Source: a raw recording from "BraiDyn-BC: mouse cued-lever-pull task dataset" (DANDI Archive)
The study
A database collected to relate cortex-wide activity to movement and to changes in behaviour while head-fixed mice learn to pull a lever after a tone for water, over 15 sessions. The same mice were also imaged at rest and, after training, under anaesthesia during sensory stimulation.

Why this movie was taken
It is one of many recordings, an excerpt not chosen for its content, from a sensory-stimulation session. Female VGluT1-Cre::Ai162 mouse VG1-GC#73, 139 days old, anaesthetised. GCaMP6s in excitatory neurons reports population calcium, not single cells, imaged wide-field through the intact skull. Olfactory bulbs at top, visual cortex at bottom, left hemisphere on the left (the picture may be rotated or mirrored). Left panel: blue-excited fluorescence, fixed contrast. Right panel: blue minus violet dF/F against each pixel's 25th percentile in this clip, black -5.5%, white +19.7%; some blood-flow signal may remain on vessels. Clip 0 to 59.4 s, 199 frames, each averaging 9 raw frames (about 0.3 s). Stimuli: right whisker pad 3.8-4.8 and 34.4-35.4 s; flashing light to left eye 13.5-14.5 and 43.3-44.3 s; white noise 24.2-25.2 and 52.8-53.8 s. Spatial scale not recorded; no behavioural video.

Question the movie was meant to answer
Does cortical activity change around each stimulus, where and when, and what activity occurs between stimuli?

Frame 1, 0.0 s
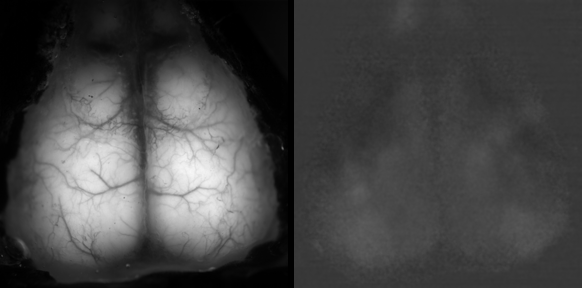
The dorsal cortex of an anaesthetised mouse is imaged through the intact skull, both hemispheres flanking the midline sinus, with the olfactory bulbs in front and visual cortex behind. Excitatory neurons carry GCaMP6s, so each patch of fluorescence pools calcium from many cell bodies, dendrites and axons; haemoglobin absorbs the light, which is why surface vessels appear dark against the tissue. Spikes and synaptic input admit calcium within milliseconds, but GCaMP6s decays over about a second, so brief volleys will look prolonged.

Whisker, visual and auditory signals reach their primary areas through the thalamus. Whisker and visual routes mostly cross, so the right-whisker stimulus should favour left barrel cortex and the left-eye flash right visual cortex, while noise should engage the auditory cortices at the lateral edges. In other work, anaesthetised cortex also generates slow, often bilateral waves that can mask or mimic such responses.

No stimulus has yet arrived. Calcium is slightly above reference, by about 2-3%, in posterolateral cortex of both hemispheres, including visual territory, and about 1% up in the left olfactory bulb, while frontolateral cortex sits near reference. That reference is each pixel's own low-activity level in this clip, not true silence. This faint, roughly symmetrical pattern is probably the tail or start of spontaneous activity; one frame cannot tell which.

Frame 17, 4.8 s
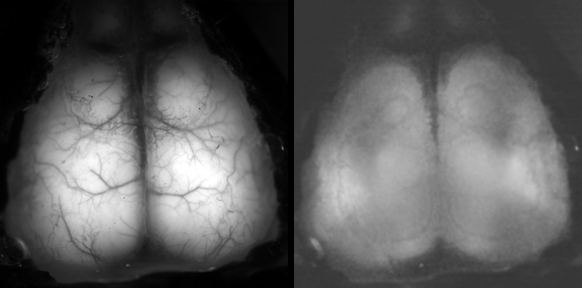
The anaesthetised cortex is alternating between widespread active and quiet states, and a new active state is already starting as the whisker stimulus arrives. Calcium falls across both hemispheres by 0.9 s, so the first frame probably caught the tail of a wave. It then rises through medial and posterior cortex from 1.2 to 2.1 s, and collapses again by 3.3 s. Such cycles probably reflect recurrent excitation that recruits neighbouring and, through the callosum, opposite-side neurons until adaptation silences them.

Paired patches in medial somatosensory-parietal cortex, probably near the hindlimb and trunk areas, begin to rise at 3.6 s, in a frame that is mostly over before the whiskers are stimulated at 3.8 s, while the rest of cortex is still falling. They strengthen at 3.9 s, and left barrel cortex is not ahead of the right. By 4.8 s nearly all dorsal cortex is active, more strongly than in the earlier wave, with peaks in lateral cortex of both hemispheres around barrel territory. Whisker input may have boosted or steered this wave, but its early medial start and its symmetry favour a spontaneous event; no crossed response stands out.

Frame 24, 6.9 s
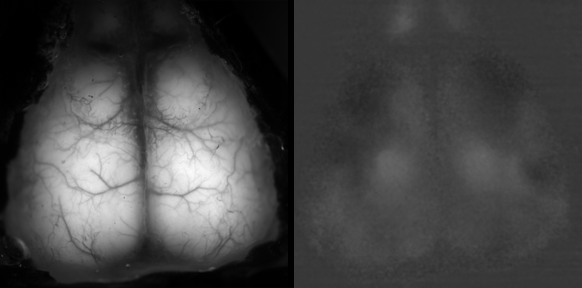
The cortex-wide wave is shutting down in a regional order. Lateral cortex, including barrel territory, holds its peak until about 5.1 s and then fades. The paired medial somatosensory-parietal patches strengthen as it does so, and are brightest at about 5.4-6.0 s. Frontolateral areas dim early; by 6.9 s most cortex is near baseline, leaving faint medial patches, with a tail reaching posterolaterally on the right.

The medial patches lit first and are going out last, so those neurons probably either sustain or renew firing while adaptation and inhibition silence their neighbours. Because GCaMP6s decays slowly, most spiking probably stopped before the last frames. Left barrel cortex does not outlast its partner, giving no support for a lasting crossed whisker response. Frontolateral signal ends below the reference level, fitting post-wave silence or incompletely corrected blood flow.

The left olfactory bulb, meanwhile, climbed slowly while the wave grew, roughly doubling its signal between 3.9 and 5.7 s, and stays up as cortex quiets, so its excitatory cells, or its blood flow, probably follow a slower rhythm.

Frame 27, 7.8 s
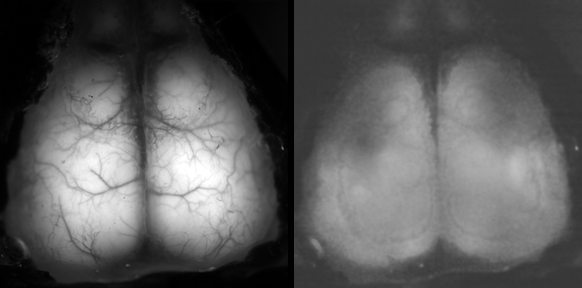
A new wave sweeps the cortex with no stimulus present, about 2-3 s after the whisker stimulus ended, so the network is probably re-igniting itself as its neurons recover from adaptation. The still-faint medial somatosensory-parietal patches brighten first, at 7.2 s, along with midline cortex and left posterior cortex, which leads the right. By 7.5 s activity covers most of both hemispheres. At 7.8 s the strongest focus has moved to right lateral cortex, around barrel territory, while frontolateral areas lag, especially on the left.

This medial-to-lateral order resembles the wave at 3.6-4.8 s, which strengthens the case that whisker input was not needed for that event. The new focus also lies on the same side as the stimulated whiskers, so it is unlikely to be a delayed crossed response. Residual excitability in the medial patches may have seeded this wave, with horizontal, callosal and thalamic connections spreading it.

The left olfactory bulb barely changes and the right brightens only slightly, so neither shows a swing to match the cortical one.

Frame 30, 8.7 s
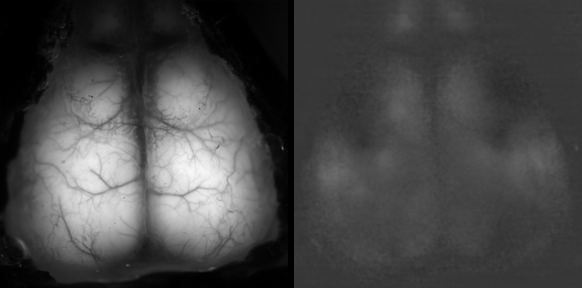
The second wave shuts down almost as fast as it arose, leaving the cortex near baseline about 1.5 s after ignition. Left lateral cortex, around or just lateral to barrel territory, joins the right-sided focus at 8.1 s, while medial and posterior cortex is already dimming. By 8.4 s calcium is falling nearly everywhere. So steep a decline, with a slow indicator, implies that most neurons stopped firing together around 7.8-8.1 s, probably through adaptation and inhibition.

What remains at 8.7 s is paired lateral patches and paired medial frontal patches, probably secondary motor cortex. Whisker sensory and frontal motor areas are strongly interconnected in other work, so they may sustain each other briefly; late recruitment would also leave a tail. The medial somatosensory-parietal patches do not dominate this time, so their going out last in the previous wave was not a fixed rule.

Frontolateral cortex again drops lowest, and the olfactory bulbs stay modestly raised through the collapse.

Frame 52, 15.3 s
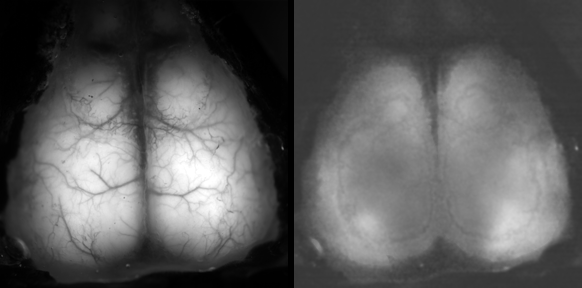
The flash to the left eye drives the clearest crossed sensory response so far. At 13.8 s, about 0.3 s after flash onset, right posterior cortex, covering visual territory, is the only region whose calcium clearly rises. By 14.1 s it is stronger there, left visual and retrosplenial cortex have joined weakly, and frontal and lateral cortex is still dimming. Retinal signals through the thalamus probably start this.

By 15.3 s nearly all cortex is active, strongest in right visual and posterolateral cortex, with a smaller left posterior focus. The visual volley probably ignited this wave; in other work flash-evoked waves start posteriorly and spread forward [PMC9722264]. A spontaneous wave coinciding with the flash remains possible.

Beforehand, calcium sank well below the 8.7 s level; silence was deepest around 10.8-12.0 s. Frontolateral cortex was not merely spared: it rose briefly on both sides at 9.3-9.6 and 10.8 s while the rest stayed quiet, so it probably fires small waves of its own. An unstimulated wave then began in the right medial somatosensory-parietal patch at 12.0 s, covered most cortex by 12.6-12.9 s, and retreated into frontolateral areas by 13.5 s, leaving the left medial patch lowest. The flash therefore met cortex just after a wave, yet still evoked a strong response. The olfactory bulbs fade slowly over these seconds, without tracking the waves.

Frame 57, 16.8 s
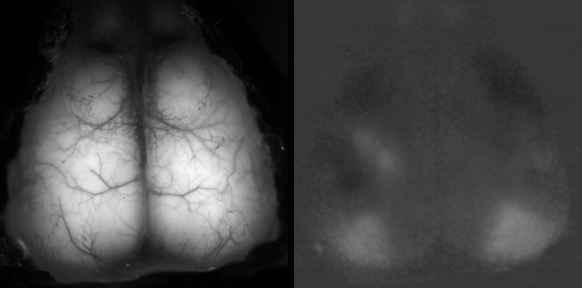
The flash-associated wave peaks and then retreats to visual territory. Calcium is highest across cortex at about 15.6 s, more than a second after the flash ended, so recurrent cortical or thalamocortical firing, rather than direct retinal drive alone, probably carries this late phase. Frontal and lateral areas then fall quickly, while the right posterolateral focus stays near its peak until 15.9 s.

Left visual cortex becomes more prominent at 15.9-16.2 s, so the crossed bias shrinks without vanishing. Callosal input, stray light to the right eye or the wave itself could each recruit it. Both visual patches outlast their neighbours to 16.8 s; prolonged firing could do this, but larger peaks also leave longer GCaMP6s tails.

An oblique strip of left somatosensory cortex emerges at 16.5 s and stands out more at 16.8 s, beside silent barrel territory and without an equal right partner. Its own calcium is still falling, only more slowly than around it, so those neurons probably stopped firing later than their neighbours rather than firing anew. Its peak was no larger than that of barrel cortex, so a long indicator tail alone does not explain it. Frontolateral cortex again sinks below reference, while the olfactory bulbs change little.

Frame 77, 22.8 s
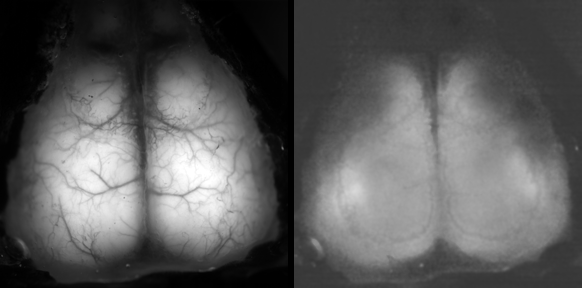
The anaesthetised cortex fires three more widespread waves, peaking near 18.0, 21.0 and 22.8 s, with no stimulus on: the flash ended at 14.5 s and the noise has not begun. This spacing of about 2-3 s fits recurrent excitation that repeatedly exhausts itself and recovers.

The first wave starts in right lateral and right frontal cortex at 17.1 s, while the left somatosensory strip is still fading; the strip re-brightens only at 17.4 s, so it probably joined this wave rather than seeding it. Parts of the strip linger at 18.9 s. By 19.8 s medial and posterior cortex has fallen well below reference, probably as synchronous silence, with frontolateral cortex spared as before 12 s.

The second wave starts in the right medial somatosensory-parietal patch at 20.1 s and barely recruits frontolateral cortex. The third starts differently, at 22.2 s, in barrel territory of both hemispheres and in frontal cortex while visual cortex is still dimming, so wave origin changes from one cycle to the next, as in rats under isoflurane [PMC7835516]. At 22.8 s paired foci flare around barrel territory, stronger on the left; with no whisker input, this shows lateralised barrel activity alone cannot identify a sensory response. The olfactory bulbs drift slowly down to reference, without following the individual waves.

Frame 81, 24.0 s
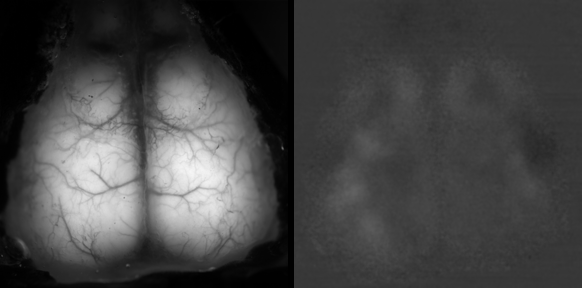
The third wave shuts down just before the noise, leaving cortex in a quiet phase as the auditory stimulus approaches. Calcium holds near its peak until about 23.1 s, then falls steeply across both hemispheres to near reference by 24.0 s, so most neurons probably stopped firing together around 23 s.

The left hemisphere quiets unevenly. Medial somatosensory-parietal cortex fades early, while three lateral foci outlast it: one in anterior somatosensory cortex, perhaps forelimb territory, one around barrel cortex, and one in lateral visual territory that stands out from 23.1 s. The right keeps only a weak lateral strip. With no stimulus on, these foci probably mark local circuits that fired longer or later, though the barrel focus was also brightest and would leave the longest GCaMP6s tail.

A patch of right lateral cortex just in front of barrel territory dips below reference, while faint frontal and frontolateral activity persists bilaterally. This low starting point should make a noise response easier to see, but a spontaneous wave is also due within 1-2 s.

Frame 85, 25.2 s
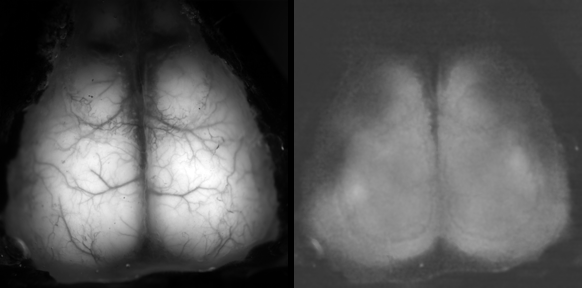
The cortex re-ignites while the noise is on, but the wave does not begin in auditory territory. Calcium first sinks a little further by 24.3 s, so the quiet phase continues just past noise onset. By 24.6 s, about 0.4 s into the noise, activity rises broadly and almost symmetrically, strongest around left barrel cortex and along a right lateral somatosensory strip. Those two sites held residual activity through the quiet phase and may have helped seed the wave, but the medial somatosensory-parietal patches, which had gone quiet, rise just as steeply.

Activity then spreads across nearly all medial, frontal and posterior cortex by 24.9 s and strengthens by 25.2 s, making the foci less distinct, while frontolateral areas lag again. The posterolateral edges, nearest auditory cortex, brighten with the wave but neither lead nor dominate; auditory cortex may lie partly out of view.

Noise could have triggered or hastened the wave through the thalamus, but its start, about 1.5 s after the last wave began to collapse, also fits the spontaneous rhythm. This trial cannot separate the two.

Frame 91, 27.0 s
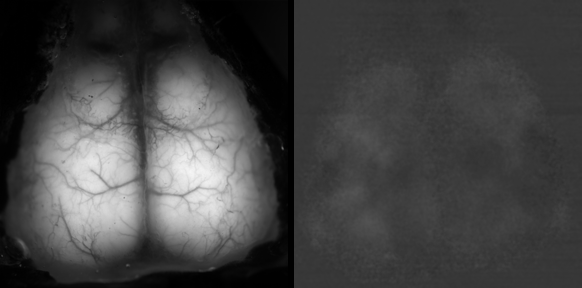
The wave that began during the noise peaks at about 25.8 s, 0.6 s after the sound stopped, then collapses to near reference by 27.0 s. Recurrent cortical or thalamocortical firing probably carried this late peak, with adaptation and inhibition then ending it.

The left barrel focus intensifies until 25.8 s, and a second focus in left lateral visual territory joins at 25.5 s, while the right somatosensory strip loses its prominence. Both posterolateral margins brighten, but only with the wave, so an auditory response still cannot be isolated. Frontolateral cortex fills in late, around 26.1-26.4 s, as medial areas already dim.

As the wave fades, left anterior somatosensory, barrel and lateral visual foci again outlast their neighbours, the same trio that persisted at 24.0 s before any noise. This recurrence suggests that local left-hemisphere circuits fire longer or later regardless of stimulus, though GCaMP6s decay after strong peaks contributes. Weak frontal activity also lingers, more on the right.

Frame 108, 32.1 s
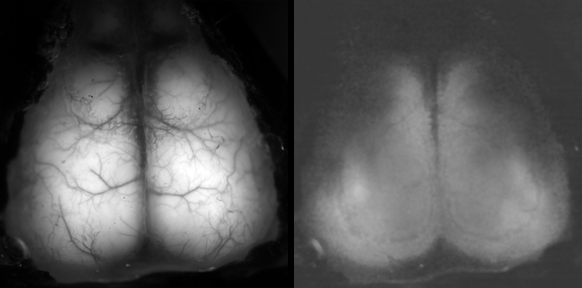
Most of the cortex stays silent for about 3 s after the noise wave, then re-ignites with no stimulus on. By 27.9 s medial and posterior calcium is well below reference, and it sinks further to 30.6 s, deepest in parietal and posterolateral cortex. Most neurons there have probably stopped firing together, though incompletely corrected blood flow may deepen the dip. Frontolateral cortex is not silent with them: it rises briefly on both sides at 27.9-28.5 s and, with left lateral cortex, again at 30.0 s, as it did around 9.6 and 10.8 s. Local frontolateral circuits probably fire small waves that fail to recruit the rest.

The new wave starts at 30.9 s in frontal and left lateral cortex, a little ahead of the right. It is widespread by 31.2 s, with its strongest focus around left barrel cortex, while visual cortex lags on both sides. By 32.1 s visual and posterolateral cortex have caught up, paired lateral foci are brightest, and frontolateral areas are already back near reference.

Posterior activation after a long silence therefore does not require light, so the early right-sided rise remains the better evidence for a visual response to the flash; here posterior recruitment comes late and is nearly symmetrical.

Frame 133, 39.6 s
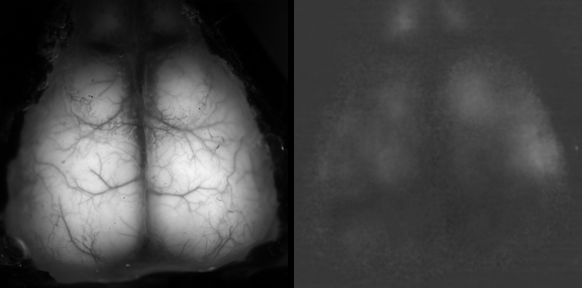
The second right-whisker stimulus arrives as cortex quiets, and a strong wave begins while it is on, but the crossed bias appears only later. The preceding wave, still strong at 33.3 s with paired lateral foci, has collapsed by 34.5 s to faint lateral and left medial somatosensory remnants. At 34.8 s, about 0.4 s after onset, calcium jumps across both hemispheres, with left and right barrel territory nearly equal. Left barrel cortex pulls ahead at 35.4-35.7 s, to about 19% against 13% on the right. Thalamic input may have triggered or biased this wave, but a symmetrical start is not what a crossed volley predicts, and the same focus flared at 22.8 and 25.8 s without whisker input.

The wave then surges again instead of ending: at 36.6 s right barrel territory becomes strongest as left barrel and visual cortex dim, and by 37.2 s left barrel cortex re-fires beside paired frontal motor foci. Callosal and sensorimotor links could relay activity this way, although a second spontaneous wave is possible. By 39.6 s most cortex is silent, while right lateral and frontal patches re-fire together.

The olfactory bulbs brighten from about 35.1 s onward, as cortex activates, and remain up as it falls silent. They also rose through the first whisker-period wave, but two coincidences do not show a response.

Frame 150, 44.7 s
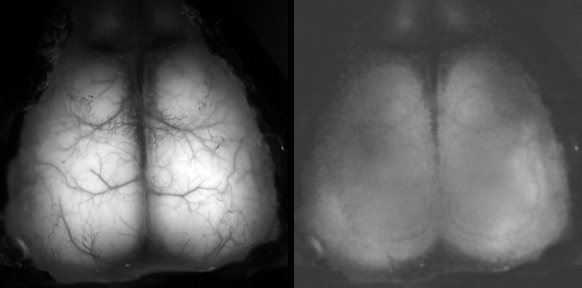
The second left-eye flash repeats the crossed visual response of the first, this time out of a silence. At 43.5 s, about 0.2 s after flash onset, right visual cortex begins to rise while most cortex is still sinking. By 43.8 s it is clearly active, with retrosplenial cortex joining and left visual cortex weaker, while lateral somatosensory cortex on both sides is still below reference. In the spontaneous wave near 31.2 s visual cortex lagged, so its early, right-biased rise in both flash trials points to thalamic visual drive. Frontolateral cortex had also brightened, but from 42.9 s, before the flash, and it stalls at 43.5-43.8 s, so that is probably a separate local event.

By 44.7 s nearly all cortex is active, strongest in right barrel territory and right posterolateral visual cortex. Recurrent and corticocortical excitation probably spread the activity beyond visual areas.

Beforehand, an unstimulated wave filled both hemispheres at 40.5 s. The right lateral patch that re-fired at 39.6 s was among its brightest sites and still the brightest at 42.0 s, so it may have seeded the wave; a left medial somatosensory spot then outlasted it to 43.5 s. The olfactory bulbs peak near 41.1 s and decline slowly through the flash, without following the cortical swings.

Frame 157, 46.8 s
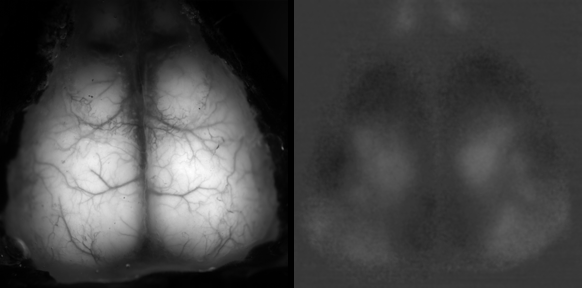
The flash-associated wave peaks and shuts down much as it did after the first flash. Right barrel territory leads at 45.0 s, and right posterolateral visual cortex catches up by 45.3 s, about 1 s after the light stopped. The visual focus still dominates at 45.6 s as the barrel focus fades. Recurrent cortical or thalamocortical firing probably prolongs this response; its matching delay and right-sided bias in both trials strengthen the case for crossed visual drive.

The posterior midline, probably retrosplenial cortex, joins early but stops rising from about 44.4 s while lateral cortex is still climbing, then falls at 45.6 s while right visual cortex holds. At 46.2 s calcium is dropping almost everywhere, yet the paired medial somatosensory-parietal patches brighten again, more on the right, where the signal climbs from about 8 to 9.5%. A fading GCaMP6s tail cannot rise, so these neurons fire late, as after the first whisker-period wave, when the same patches strengthened as lateral cortex faded. Visual remnants stay on both sides; all are faint by 46.8 s. Frontolateral and left lateral cortex fall below reference.

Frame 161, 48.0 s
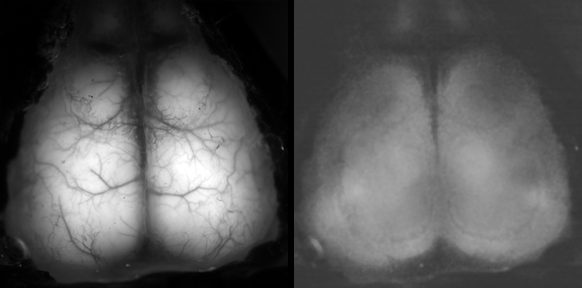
A new wave ignites with no stimulus on, more than 2.5 s after the flash ended, and spreads from frontal and lateral cortex to posterior cortex. By 47.1 s calcium rises in frontolateral and lateral somatosensory areas around the fading medial patches, while visual and retrosplenial cortex stay low. Left barrel territory flares by 47.4 s, with a weaker right lateral partner; posterior cortex catches up only at 47.7-48.0 s, as frontolateral areas already dim.

Visual cortex may lag because its neurons are still adapted after the flash wave. It also lagged near 31.2 s after a long silence, however, so late recruitment may be its usual place in some spontaneous waves. This strengthens the contrast with the flash trials, where right visual cortex rose early.

The left barrel focus emerges beside cortex that was below reference at 46.8 s, so strong residual activity is not needed at a site for it to flare; that circuit is probably just highly excitable. The right medial somatosensory-parietal patch re-brightens by 48.0 s.

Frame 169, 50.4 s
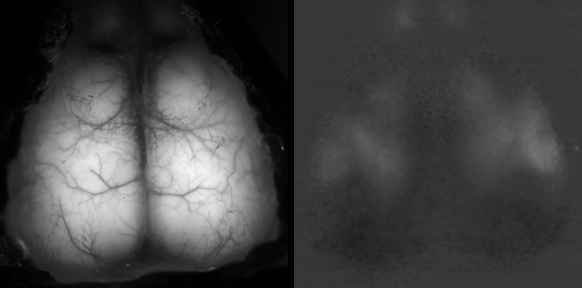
The unstimulated wave gains a second surge instead of ending, this time centred on medial somatosensory-parietal cortex. At 48.3 s the right medial patch intensifies while lateral cortex beside it dims. By 48.9 s its left partner nearly matches it, the left barrel focus has lost prominence, and right lateral and frontal areas are active again. Local circuits can therefore quiet and re-fire within one prolonged active period. Callosal links or shared thalamic input could pair the medial patches.

Calcium falls from 49.5 s and has collapsed in posterior and midline cortex by 50.1 s, probably through adaptation and inhibition. A right lateral somatosensory focus and the oblique left somatosensory strip seen at 16.5 s persist to 50.4 s, with weaker right frontal activity. The right medial patch was brighter at the peak yet fades sooner, and the lateral focus almost holds level between 49.5 and 49.8 s as the medial patch drops steeply, so the lateral neurons are probably firing late rather than just leaving a longer GCaMP6s tail. Visual cortex is below reference, and the olfactory bulbs fade slowly.

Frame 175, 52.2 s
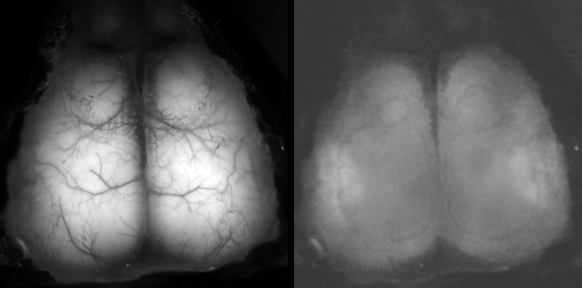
The cortex re-ignites from medial somatosensory-parietal areas with no stimulus on, about 1.5 s before the second noise is due. Calcium first sinks to 51.0 s, deepest in visual, posterolateral and midline frontal cortex, while frontolateral areas already rise a little on both sides. The right lateral focus fades, but the oblique left somatosensory strip holds through this trough. At 51.3 s the strip's medial end and its right partner brighten while posterior cortex is still low, which supports the strip's suspected seeding role. The right patch had nearly faded yet rises as strongly, so shared thalamic or callosal drive could also start both.

Activity fills medial and posterior cortex by 51.6-51.9 s, then peaks in barrel territory on both sides at 52.2 s, slightly more strongly on the left. This repeats the medial-to-lateral order of the early waves, probably through recurrent spread. The olfactory bulbs continue a slow decline that does not follow the wave.

The noise will therefore meet an already active cortex, making a separate auditory response harder to see.

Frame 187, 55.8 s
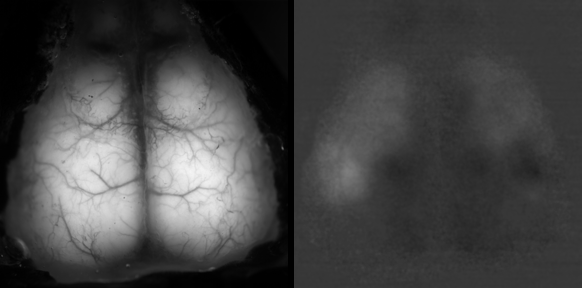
The cortex re-ignites during the second noise, again without a clear start in auditory territory. I expected the noise to meet an active cortex, but the earlier wave has mostly collapsed by 52.8 s, leaving lateral and frontal remnants. At 53.1 s, about 0.3 s into the noise, calcium rises in the medial somatosensory-parietal patches, most clearly the right, while lateral and frontal remnants are still fading. By 53.4 s it climbs through medial and posterior cortex, and by 54.0 s nearly all cortex is active, with left barrel territory strongest.

Both noise trials therefore show a wave within about 0.4 s of onset. This is consistent with thalamic triggering, but the starting sites differ and spontaneous waves are frequent. Posterolateral cortex stays bright on both sides at 54.6 s as frontolateral areas dim. Auditory input might contribute, though visual areas share this late activity.

Near-synchronous silencing follows by 55.2 s. With the noise off, left barrel territory then re-fires at 55.5 s, and it is already fading at 55.8 s as frontolateral cortex rises from below reference. Medial and posterior cortex stays silent, so this is so far a local event like the earlier frontolateral ones, not a cortex-wide wave.

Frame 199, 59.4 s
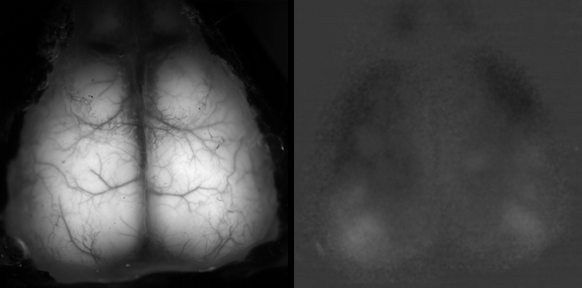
The frontal-and-lateral activity of 55.5-55.8 s dies out without becoming a cortex-wide wave. By 56.4 s only a fading left barrel focus stands out, and posterior cortex never joins, so local firing in this excitable circuit does not guarantee spread. Most neurons then probably fall silent together: calcium is far below reference at 57.0-57.6 s, with right frontolateral cortex relatively spared.

With no stimulus on, the network re-ignites at 57.9 s in right lateral cortex, just in front of barrel territory. By 58.2 s frontal and paired lateral somatosensory areas are active, strongest around right barrel territory, while visual cortex lags on both sides. Posterior cortex fills by 58.8 s as frontolateral areas dim, probably through recurrent spread, repeating the order near 31.2 and 47.1 s.

At 59.4 s paired visual foci outlast the collapse, more strongly on the left. Lingering visual activity therefore does not require light, leaving the early right-sided rise as the best evidence for flash responses. The olfactory bulbs stay slightly low throughout, uncoupled from this cycle.

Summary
In this anaesthetised mouse, excitatory neurons across both hemispheres alternate between shared firing and shared silence, and waves recur every few seconds with or without stimuli. Recurrent, callosal and thalamocortical excitation probably spreads each wave, and adaptation and inhibition probably end it; the movie shows calcium, not these mechanisms. GCaMP6s decay prolongs each event.

Early waves (3.6-7.8 s) began in medial somatosensory-parietal cortex and moved laterally. Unstimulated waves peaked near 18.0, 21.0 and 22.8 s, each from a different site. Others, from 30.9, 47.1 and 57.9 s, began in frontal and lateral cortex, with visual cortex joining late. Silence was deepest around 10.8-12.0, 28-30.6, 43 and 57.0-57.6 s; in several of these silences frontolateral cortex kept firing small waves of its own.

Both left-eye flashes were followed by early, right-biased visual activity (13.8 and 43.5 s), then cortex-wide waves. Waves also accompanied the whisker and noise stimuli, but resembled spontaneous ones. At 59.4 s paired visual foci outlasted a final unstimulated wave.

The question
The movie answers partly. Activity between stimuli is clear: strong, mostly bilateral waves and silences, as at 7.8, 21.0, 31.2, 40.5 and 48.3 s. Visual responses are well supported: right visual cortex rose about 0.2-0.3 s after both flash onsets while most cortex was still falling, and stayed favoured at 15.3 and 45.6 s. Its gain over left visual cortex exceeded any seen away from flashes in this clip, and both flashes in another recording of this mouse gave the same bias. Whisker responses are unproven: the first wave began in medial cortex at 3.6 s, mostly before the stimulus, and was symmetrical; the second began symmetrically at 34.8 s, and its later left barrel bias (35.4-35.7 s) was matched without stimulation (48.3, 55.5 s). Noise coincided with waves (24.6, 53.1 s) that did not start in auditory territory, which may be partly out of view. Two trials each cannot exclude coincidence for whiskers or noise.

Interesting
1. Some somatosensory circuits re-fire or outlast their neighbours: the medial patches brightened again while other cortex fell (5.4-5.7, 46.2 s), and the left oblique strip lingered (16.5, 50.4 s) and preceded the 52.2 s peak. They may seed waves, although right lateral cortex led at 17.1 s. The late medial firing is fairly certain, seeding is not. Local optogenetic silencing, alongside faster indicators, could test it.

2. Frontolateral cortex often keeps a different phase from posterior cortex: active alone in silences (9.3-9.6, 10.8, 27.9-28.5, 30.0, 42.9-43.2 s), early in some waves (47.1 s) and late in others (24.6-26.4 s). This could reflect more than one wave generator. The phase differences are fairly certain, the generators speculative. Long recordings with multisite electrophysiology, plus callosal or thalamic silencing, could test it.

3. The olfactory bulbs change over tens of seconds with little relation to single cortical waves: they rose from 3.9 s and again from 35.1 s, peaked near 41 s, then declined to below reference by 59.4 s. Both rises overlapped whisker stimulation, but other recordings show large bulb swings without a consistent link to it. This could mean breathing- or odour-linked activity, or uncorrected blood flow. Confidence in independence is moderate. Recording respiration, blocking the nostrils and imaging GFP control mice would separate these.

